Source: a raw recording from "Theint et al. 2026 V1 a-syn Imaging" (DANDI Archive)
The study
Lewy body dementias involve alpha-synuclein aggregates in cortical neurons and impaired visual perception. Thy1-jRGECO1a mice received alpha-synuclein pre-formed fibrils, which seed such aggregates, or a control solution in primary visual cortex (V1), and were imaged awake through a cranial window over the following months.

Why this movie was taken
It is one of many recordings of spontaneous and visually evoked activity, collected to compare activity between groups and over time. Here the mouse is awake, head-fixed, facing a black screen, 4 months after injection; the file does not say which injection it had. The field is in upper layers of V1. jRGECO1a, a red calcium indicator, brightens in neurons and their processes when they fire; it does not report aggregates. Left: fluorescence. Right: rise above baseline (dF/F against each pixel's 30th percentile in the clip, black 0% to white +92%) in the same field; faint flickering grain is photon noise. Pixels are 1.1 µm. The 59.6 s clip (raw frames 1751-2350 of 3000, 10 Hz) has 150 frames, each averaging four raw frames, 0.4 s apart. Frames were rigidly aligned (largest shift 7 raw pixels); motion in depth remains, and bleaching is uncorrected. The picture may be rotated or mirrored.

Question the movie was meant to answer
Which neurons and processes are spontaneously active without a visual stimulus, how often, and how is activity distributed over the field and time?

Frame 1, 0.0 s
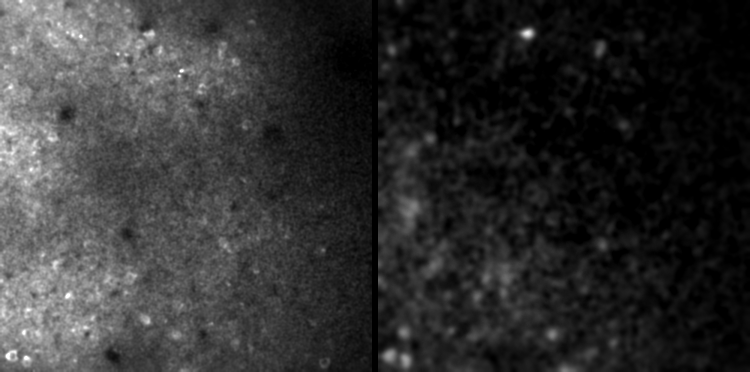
Excitatory neurons in upper V1 of an awake mouse sit in a dense felt of dendrites and axons, the neuropil. When a Thy1-jRGECO1a neuron spikes, calcium enters through voltage-gated channels and jRGECO1a brightens within tens of milliseconds, then fades as calcium is pumped out; in V1 of Thy1-jRGECO1a mice the signal halves in about 0.11-0.18 s [PMC6181368]. Each 0.4 s frame therefore blends several spikes, and a cell can look bright in one frame and dark in the next. With only a black screen to look at, activity should come mainly from recurrent cortical circuits, thalamic input and arousal or movement. The clip asks which cells take part and how often; alpha-synuclein seeding could alter this, but this animal's injection is unknown.

At this moment the network is mostly quiet, with sparse firing. One compact, soma-sized source near the upper edge is strongly raised and coincides with a bright body in the raw fluorescence, probably a neuron in or just after a burst. Ring-shaped somata in the lower corner, their nuclei dark because the indicator stays mainly in the cytoplasm, are moderately raised. Around them the neuropil shows a weak, patchy rise, perhaps shared subthreshold-to-spiking input or the tail of an earlier event. Many bright puncta show no rise. Dark round gaps are probably blood vessels. The dim opposite side carries little signal, so silence there is uncertain.

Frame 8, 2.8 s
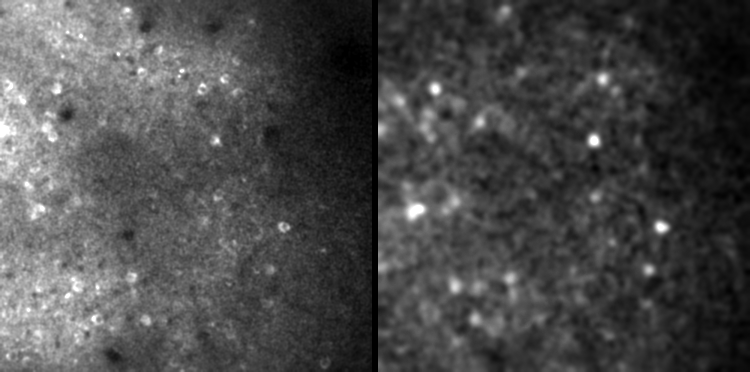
The network switches from scattered single-cell firing to a shared event. Until 2.0 s, a few somata flare in turn and lose most of their signal within about 0.4-0.8 s, including two neighbours on the bright side that fire about a second apart. This suggests brief bursts in different cells. The patchy neuropil rise at 0.0 s was gone by 0.4 s, which favours the tail of an earlier event.

By 2.4 s neuropil calcium rises across most of the field, while most somata are only weakly raised. By 2.8 s it is stronger and more than ten somata are bright, several as clear rings, including two on the dimmer side. A broad synaptic drive probably reached many dendrites and axons and pushed a subset of neurons to fire, perhaps through recurrent input or arousal; neither was measured. Vessel shadows and fixed puncta persist, so a depth shift alone is an unlikely explanation, though it could contribute.

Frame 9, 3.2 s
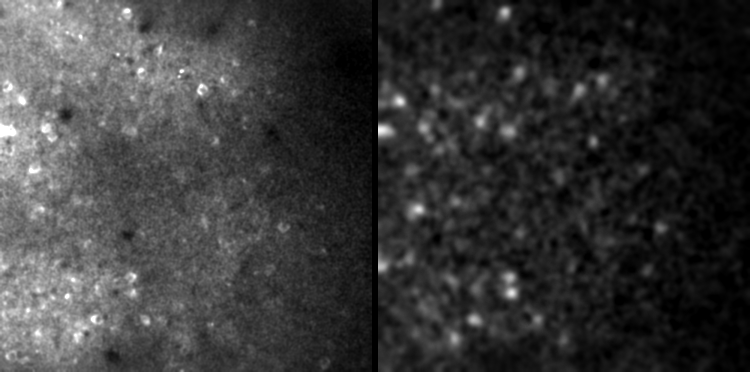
The shared event is ending, but firing continues as a changing set of neurons. Neuropil calcium has fallen sharply across the field within 0.4 s, from about 33% to 18% above its baseline, which suggests the common drive weakened while pumps and exchangers cleared the calcium. The brightest somata at 2.8 s, including both on the dimmer side, lose most of their rise. One strong soma near the upper bright edge drops to almost nothing.

Other neurons rise as these fade. In one close pair in the lower field, one cell stays raised while its neighbour brightens further, and several more somata brighten along the bright side and in the upper field. The cells therefore did not peak together; probably the drive, or recurrent excitation following it, reached threshold at different times in different neurons.

The abrupt somatic losses fit jRGECO1a in these mice, which can lose most of its signal within 0.4 s once spiking stops [PMC6181368]. The vessel outlines and fixed puncta are unchanged, so the turnover is mainly a change in which cells fire.

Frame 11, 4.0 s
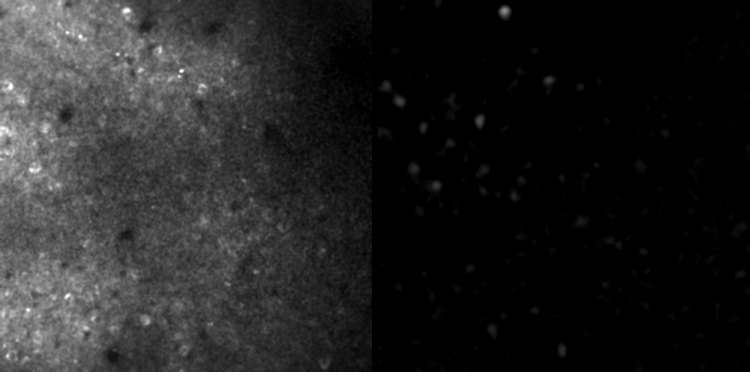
The shared event ends, leaving only a few neurons with raised calcium, because broad synaptic drive has probably lapsed and pumps are clearing what entered. The shutdown is staggered: by 3.6 s the close pair in the lower field and most other bright somata there have lost their rise, while the soma at the upper edge brightens further and another below it newly flares. Both fade by 4.0 s, although the upper-edge cell remains the strongest source. The lower field therefore falls quiet before parts of the upper field, but this single sequence does not establish a travelling wave.

Between 3.6 and 4.0 s neuropil drops to slightly below its usual baseline almost everywhere. Only about an eighth of its rise survives the 0.4 s, which matches the indicator's half-decay of 0.11-0.18 s in such mice [PMC6181368] if input stopped almost completely just after 3.6 s. The fixed puncta keep their brightness, so the lasers or detectors did not dim and the focus did not visibly change. A synchronous withdrawal of input, perhaps with some inhibition, is the simplest reading, though inhibition is not reported here.

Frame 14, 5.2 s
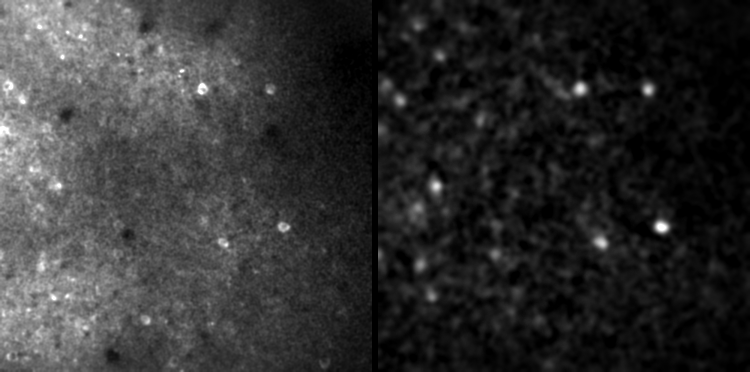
The network returns to sparse firing: a handful of separated neurons burst while the neuropil stays only weakly raised, unlike the broad event at 2.8 s. At 4.4 s almost nothing is active, and the upper-edge soma has faded. By 4.8 s about five somata are bright, two on the bright side and three toward the dimmer side, several of them rings with dark nuclei. Through 5.2 s the two bright-side cells decline, one only slightly, while the brightest dimmer-side cell climbs further, so it probably keeps spiking. Its neighbour also climbs, and a soma in the upper field newly flares, with a faint streak beside it that may be a dendrite.

Neuropil calcium recovers across the field between 4.4 and 4.8 s, from just below baseline to about 12% above it, as these cells begin to fire. Fixed puncta and most vessel outlines stay the same, so this is probably a return of mild shared input after a brief lull rather than refocusing. The opposing changes between cells that follow favour independent bursts on top of that input.

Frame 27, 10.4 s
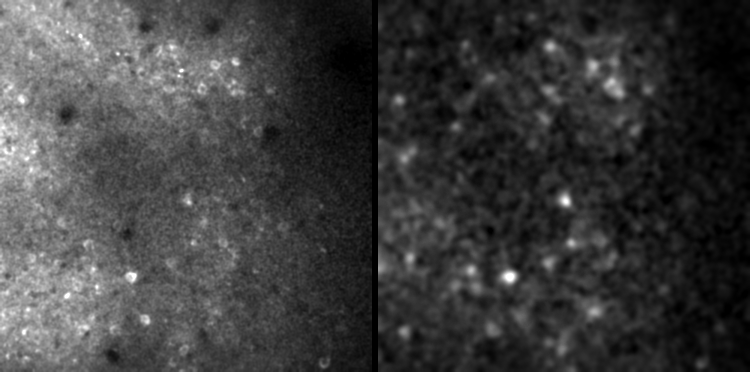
Firing passes between neurons and then builds into a shared event by 10.4 s, with neuropil calcium about 23% above baseline, roughly two thirds of its level at 2.8 s, and about as many bright somata. On the dimmer side, the brightest soma at 5.2 s fades by 6.0 s while its neighbour peaks, and both are nearly silent by 6.8 s. This supports separate bursts; the neighbour bursts again at 10.0 s. One bright-side soma raised at 5.2 s fades and flares again at 8.0 s, so some cells fire repeatedly.

A lower-field neuron flares strongly by 8.8 s and stays raised to 10.4 s. That outlasts a single brief transient, so it probably keeps spiking or bursts again. Neuropil rises in separate pulses: at 8.0 s, at 8.8 s after a dip, and then, after falling at 9.6 s, most strongly at 10.4 s, when it is raised across the field and a group of neighbouring somata in the upper field brightens. Broad drive that returns in pulses probably recruits these cells, with shared local input shaping which ones respond.

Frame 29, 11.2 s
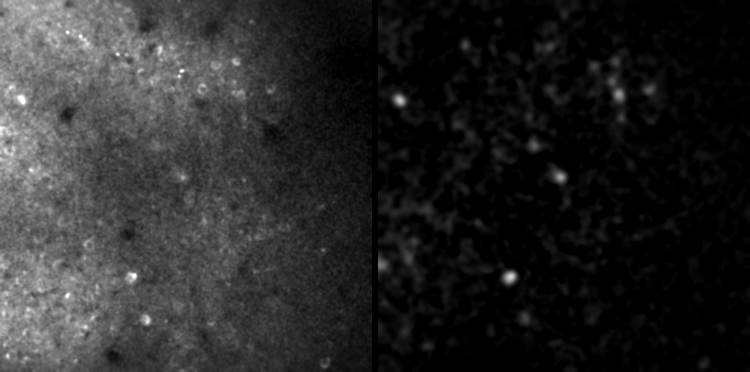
The clustered activity collapses to a few persistent neurons, probably as shared input wanes. At 10.8 s the upper-field group is still active, now mainly as a short chain of somata. By 11.2 s it is weaker and neuropil has dropped from about 18% to about 4% above baseline within 0.4 s, a fall that calcium clearance can account for once input stops. Vessel outlines and fixed puncta do not change with it, so cells that fade here have probably stopped firing rather than left the focal plane.

The remaining cells show that firing can outlast the shared input. The lower-field neuron is as bright at 10.8 s as at 10.4 s and remains strong at 11.2 s, which supports renewed spiking over more than two seconds rather than one decaying transient. A soma near the bright edge rises at 10.8 s as neuropil falls, and is still bright at 11.2 s. In the centre, one soma fades by 10.8 s while a separate source just above it emerges, probably successive bursts in neighbours.

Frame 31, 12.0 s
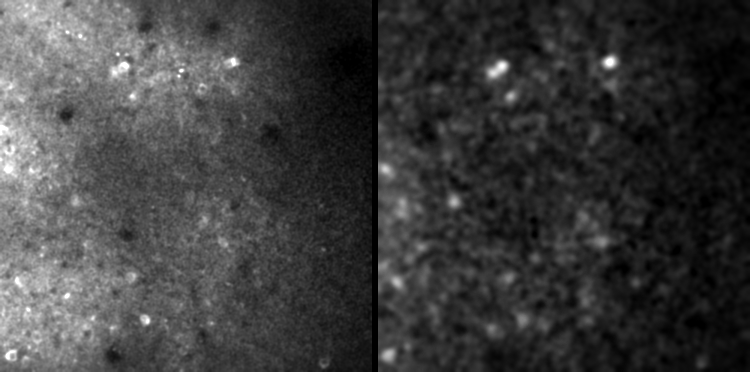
Neuropil calcium rises again across most of the field, to about 22% above baseline, while the firing passes to different neurons, probably because a broad synaptic drive is returning. The active set at 11.2 s collapses first: by 11.6 s the lower-field neuron, the central soma and the soma near the bright edge have lost most of their rise. The lower-field neuron's body remains visible in the raw fluorescence, so it is still in the focal plane and its burst has probably ended.

By 12.0 s two touching sources in the upper field flare strongly, with a weaker soma just below them that was already raised at 11.6 s. A soma at the top of the earlier upper-field chain also surges as the others fade, so that group is not firing as a unit. Several bright-side somata rise modestly. The neuropil rise is close to that at 10.4 s but only about half as many somata fire strongly, so a similar drive recruits a smaller and almost entirely different set of cells.

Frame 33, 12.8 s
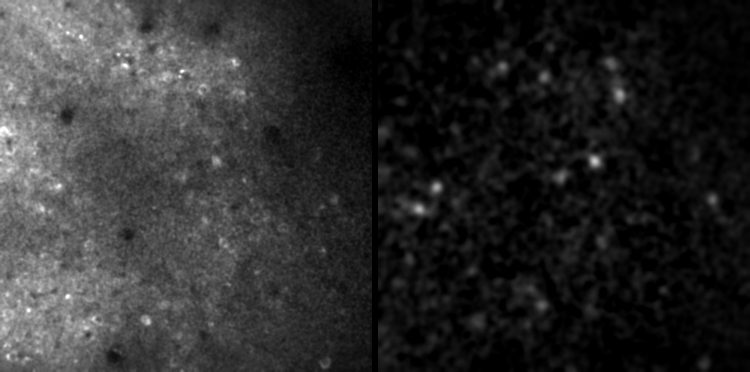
The shared rise of 12.0 s fades without drawing in more of the network: neuropil calcium eases to about 16% above baseline by 12.4 s and 8% by 12.8 s. The drive was probably too brief to recruit many further cells.

Firing instead passes between small sets of neurons. The touching upper-field sources and the soma at the top of the nearby chain stay strong through 12.4 s, then fade as the next chain member brightens. The dimmer-side neighbour that burst at 6.0 and 10.0 s is raised again at 12.0 s, peaks at 12.4 s and is dark by 12.8 s, so it bursts repeatedly at intervals of a few seconds. Two sources above it strengthen in turn, one clearly by 12.8 s. On the bright side, one soma fades as two neighbours rise, and a dimmer-side soma appears.

A bright lower-corner ring dims as its calcium falls. Since fixed landmarks do not change with it, this turnover is best read as bursts starting and stopping in different cells.

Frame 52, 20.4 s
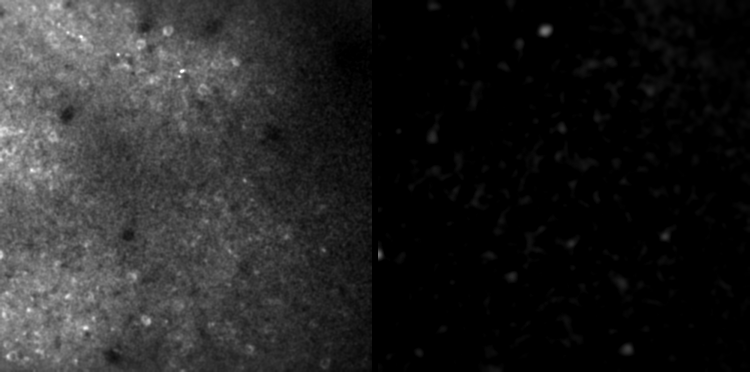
Regional drive interrupts sparse firing at 18.0 s, weaker than the events at 2.8 and 10.4 s. Before it, two separated neurons dominate at 14.0 s. An upper-field chain member raised at 12.8 s is dark at 14.0 s and bright again at 14.8-15.2 s, when neuropil rises mildly, so it probably bursts repeatedly. After near silence at 16.0 s, a lower-field soma and one above it take over at 16.8 s.

By 18.0 s neuropil calcium is raised mainly on the bright side, and the lower-field neuron that fired from 8.8 to 11.2 s flares again with several scattered somata. This probably reflects synaptic drive that is strongest locally, although background light could hide a rise on the dim side. By 19.2 s neuropil has fallen, yet one bright-side soma that was also active at 18.0 s is compact and strong and peaks at 19.6 s, so its firing outlasts the shared drive.

An upper-edge ring peaks at 20.0 s and still dominates at 20.4 s, when neuropil is at or below baseline. Fixed puncta and vessel outlines match those at 12.8 s, so this quiet is probably real.

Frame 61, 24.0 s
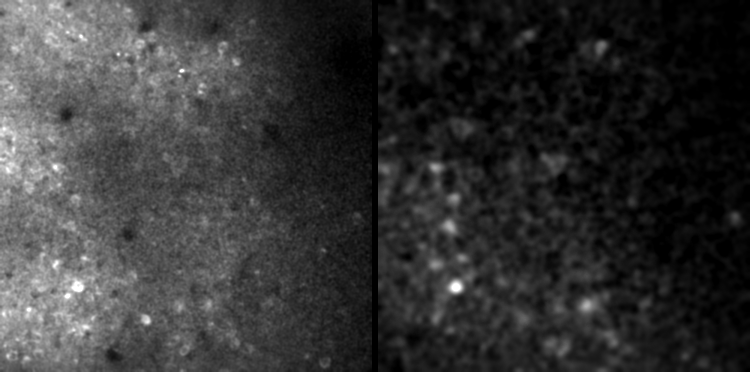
After near silence at 20.8-21.2 s, the network fires in relay: small sets of neurons burst in turn rather than joining one shared event. On the bright side, one soma climbs from 21.6 s, peaks at 22.4 s and has lost half its rise by 22.8-23.2 s. A second brightens at 22.8 s and peaks at 23.2 s, and by 24.0 s a third dominates below, with a loose column of weaker somata above it. Neuropil is now mildly raised, mainly around this lower group, so regional synaptic drive is probably recruiting them. One downward sequence does not establish a wave.

Other cells switch on and off more quickly. A strong dimmer-side soma peaks at 22.4 s, nearly vanishes at 22.8 s, then returns at 23.2 s with a beaded line, possibly its dendrite. Neuropil dips and recovers with it. Two touching upper-edge somata alternate: one leads at 22.0 s, the other at 22.4 s, and both weaken by 22.8 s. Indicator decay in these mice is fast enough for separate bursts 0.8 s apart to appear this way, and the fixed landmarks stay put, so these are probably real bursts under a briefly interrupted drive.

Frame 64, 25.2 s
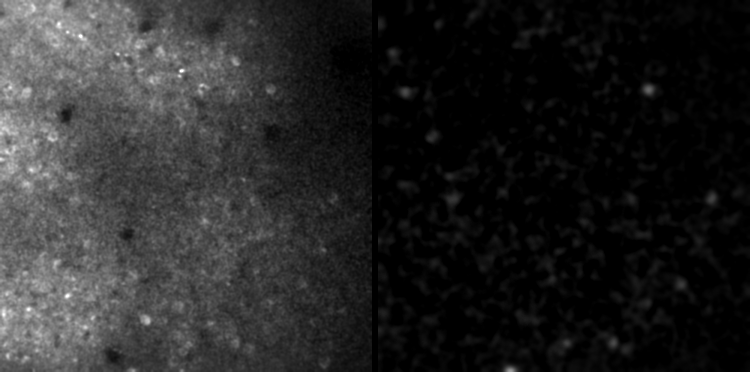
The lower bright-side group disbands and firing moves to other neurons before the network falls nearly silent, probably because the regional drive lapses. At 24.4 s the dominant lower soma is already weaker, the column above it is fading and a soma beside that column flares. By 24.8 s the lower soma is indistinguishable from its surroundings, while another well above it, the one that burst at 22.4 s, flares strongly with a weaker neighbour just below. Activity thus reappears above the column after moving down it, which argues against a steady downward wave.

Neuropil stays mildly raised until 24.8 s, then drops close to baseline across the field by 25.2 s. Calcium clearance is fast enough for this once input stops. The cell that flared at 24.8 s still shows a faint ring in the raw fluorescence as its signal falls, favouring a brief burst that ended. A dimmer-side ring near the upper vessel gap now brightens modestly, probably starting to fire.

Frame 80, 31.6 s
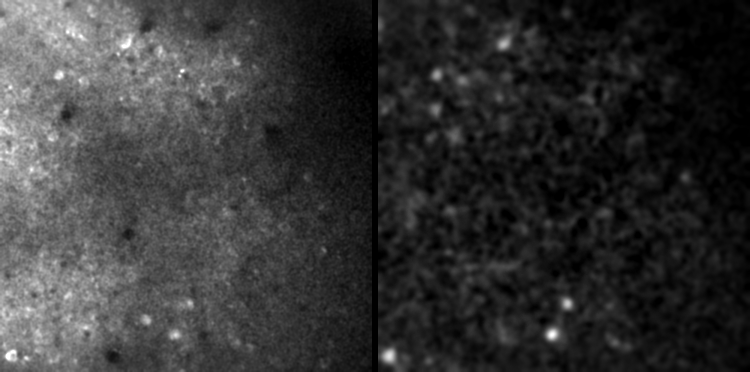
Regional drive returns by 31.6 s, after several seconds in which sparse firing passed between neurons. At 26.4 s a dimmer-side soma, one at the lower edge and a bright-side soma with a thin process, probably a dendrite, are raised; by 27.2 s all three have lost most of their rise. Neuropil calcium rises weakly at 27.2 s and again at 29.2-29.6 s, with few strong somata, so mild shared input does not reliably make many cells fire. The dimmer-side ring seen at 25.2 s is raised again at 29.6 s after fading, consistent with repeated bursting.

Two upper-field somata are strong at 30.4 s and still raised at 31.6 s, favouring continued spiking. From 30.8 s neuropil climbs, and by 31.6 s it has risen mainly on the bright side, while a lower-field pair and a lower-corner ring flare. The puncta near the upper edge stay sharp beside a strongly active soma there, so the rise is not a product of brain motion. Arousal could supply the drive, but behaviour is not shown.

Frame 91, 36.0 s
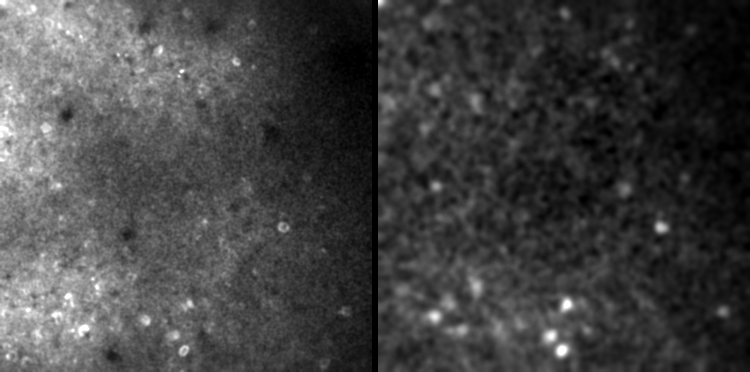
One lower-field neuron keeps firing or bursts repeatedly while shared drive around it comes and goes, and a broad shared event then appears by 36.0 s. The upper cell of the pair seen at 31.6 s stays strongly raised throughout, although neuropil calcium falls near baseline at 32.0-32.4 s and again at 35.2 s. More than four seconds is too long for one transient, so spiking probably continues without strong local drive. Its partner weakens and recovers repeatedly while it stays bright, so the two are not locked together. A faint curved process, possibly a dendrite, links the pair at 33.6 s.

Neuropil rises across the field at 34.0 s, to about 20% above baseline, with few strong somata, and eases through 34.8 s. At 36.0 s it reaches about 27%, second only to 2.8 s, most strongly around the lower bright-side group, where several somata brighten. A ring just below the pair flares, and so does the dimmer-side neuron that fired at 2.8 and 5.2 s. Broad synaptic drive has probably returned and reached many cells at once.

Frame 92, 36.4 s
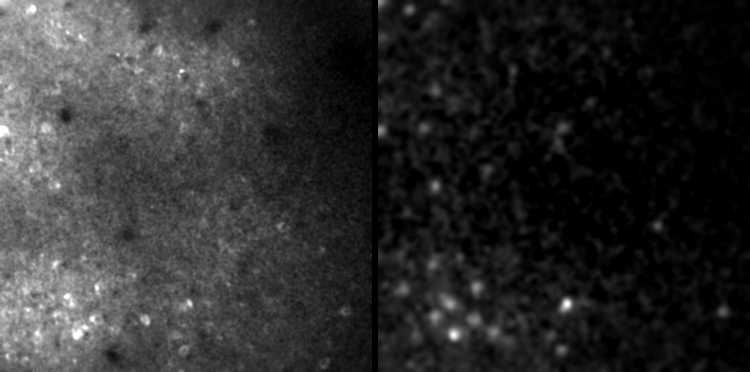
The broad event at 36.0 s ends quickly: neuropil calcium falls to about a third of its rise across the field within 0.4 s, remaining slightly raised mainly on the bright side. The broad drive has probably lapsed. The rings on the dimmer side and below the lower-field pair dim together with their signals, as expected when their calcium is cleared, while fixed puncta and vessel outlines stay the same. The shared event was therefore real but brief.

Firing in the lower bright-side group continues after it. One soma fades while several close neighbours brighten, the lowest most strongly, against the field-wide fall. Local recurrent input may be recruiting these cells in turn. The persistent lower-field neuron stays strong while its partner nearly disappears, so it probably keeps spiking, now for almost five seconds.

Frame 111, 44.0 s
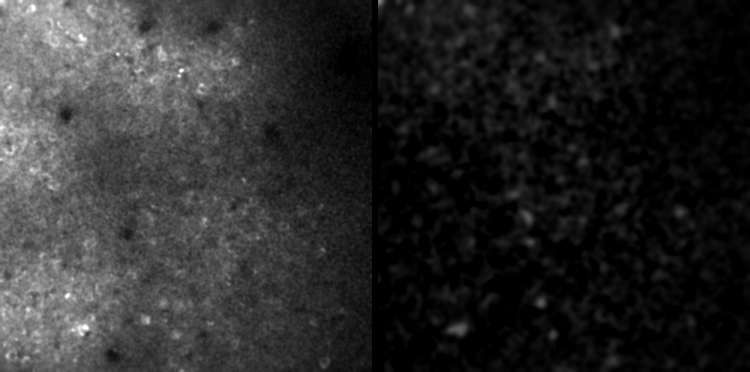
The neurons return to sparse, relay-like firing around one lull and one longer shared rise. At 36.8-37.2 s a bright-side soma and one near the far dim edge burst strongly. By 37.6 s the lower bright-side group is gone and neuropil is about 10% below its usual baseline everywhere through 38.0 s. Somatic rings, puncta and vessels are still sharp in the raw fluorescence, so this is a real lull in shared input. Three somata still stand out, including the persistent lower-field neuron.

That neuron weakens in the lull, recovers at 38.8 s, is weaker at 40.0 s and is lost by 41.2 s as a different soma nearby flares strongly. Its activity thus spans over eight seconds since 31.6 s, probably as sustained or repeated spiking. Between 41.2 and 42.4 s neuropil stays 14-18% above baseline and firing favours scattered bright-side cells, among them a soma active at 38.8-40.0 s that peaks again at 42.4-42.8 s. These signals then decline over more than a second to little visible activity at 44.0 s; one lower-field cell fades step by step, probably with dwindling spiking.

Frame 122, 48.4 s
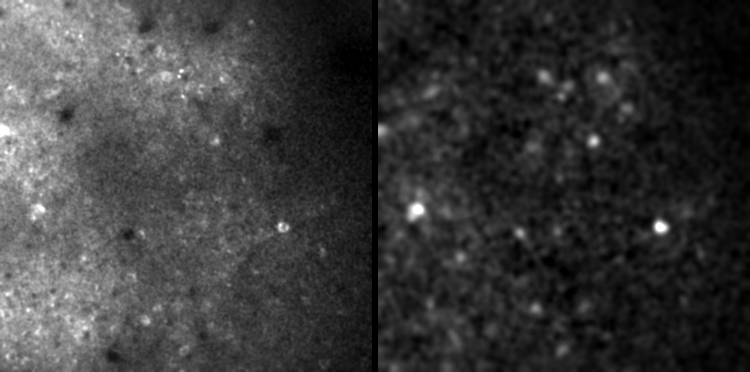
The network falls almost silent and then enters a new shared event by 48.4 s, probably because broad synaptic drive lapses and returns. Three bright-side somata, one near the upper edge and two in the lower field, are raised at 44.8 s and mostly gone by 45.6 s, consistent with brief bursts. Through 46.4-46.8 s neuropil calcium sits at or just below baseline almost everywhere, yet several somatic rings and the fixed puncta remain visible in the raw fluorescence. This quiet is therefore mainly low activity; slow bleaching contributes a few percent at most.

Between 47.6 and 48.4 s neuropil rises across the field to about 19% above baseline, most clearly on the bright side. Two widely separated neurons flare strongly, one on each side, and several upper-field somata rise moderately. Both strong cells had also fired in the 2.8 s event; the dimmer-side one, a crisp ring around a dark nucleus, also fired at 5.2, 14.0 and 36.0 s. The drive seems broad, but only a few cells respond strongly, and some of them are repeat responders.

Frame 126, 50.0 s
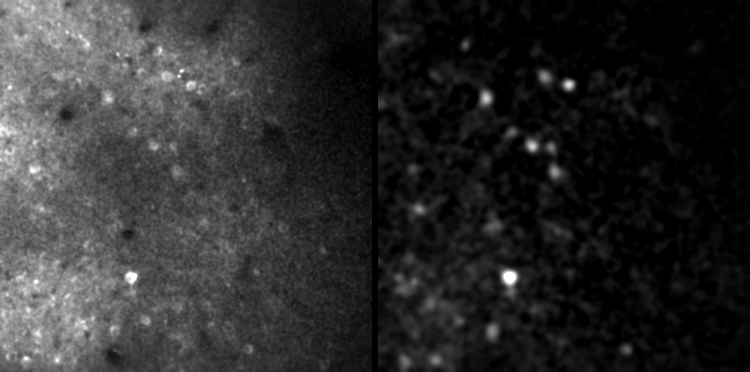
The shared drive of 48.4 s continues to 49.6 s while firing passes from one set of neurons to another. Neuropil calcium stays about 14-17% above baseline, then halves by 50.0 s. The two strong neurons at 48.4 s fade, probably as their bursts end, the bright-side one remaining weakly raised at 50.0 s and the dimmer-side one dipping and partly recovering at 49.2 s. An upper-field soma raised at 48.4 s is dark at 48.8 s, strong at 49.2 s and weak again, while a central soma does roughly the opposite. With landmarks unchanged, this looks like alternating bursts.

The lower-field flare is especially clear. This is the neuron that fired at 8.8-11.2 s and 18.0 s; its ring is visible in the raw fluorescence at 48.8 s with little rise, then becomes intensely bright at 49.6 s and stays so at 50.0 s. A loose upper-to-central group also lights up at 49.6 s and remains raised at 50.0 s as neuropil falls, so these cells' firing probably outlasts the broad drive.

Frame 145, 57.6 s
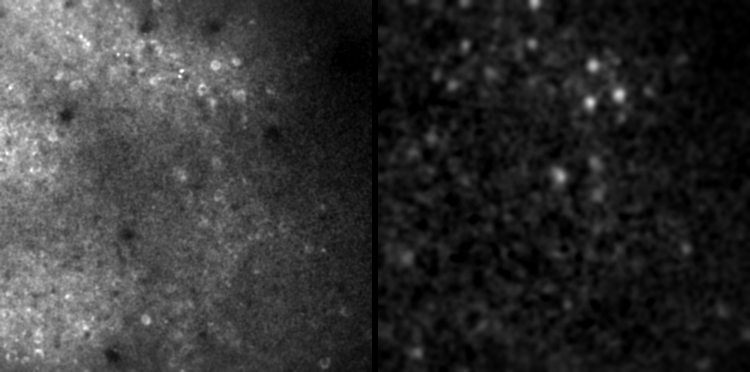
Drive returns in several pulses, each recruiting a different small set of neurons, before an upper-field cluster fires at 57.6 s. Neuropil calcium rises across the field at 50.8, 52.0 and 53.6 s, by about 16-19%, and falls between. The intense lower-field neuron is lost by 51.2 s, as a lower-edge soma flares with a short chain above it that includes the pair active at 31.6 s. The lower-edge soma is still raised at 52.4 and 53.6 s, too long for one brief transient, so it probably keeps spiking or bursts again. About ten somata are strong at 52.0 s.

A dimmer-side neuron, the one that led at 48.4 s, is weakly raised at 52.4 s and intense at 53.6 s. Few other cells respond strongly to that last pulse, so similar neuropil rises recruit very different numbers of somata. By 55.2 s nearly all this has subsided, and at 56.0-56.4 s a lower-corner soma stands out over neuropil near baseline.

By 57.2-57.6 s neighbouring upper-field somata and a central one are bright, with neuropil first raised locally and then more widely. One had been weakly raised at 56.4 s and belongs to the chain active at 10.4-15.2 s, favouring local recruitment of cells that fire together repeatedly.

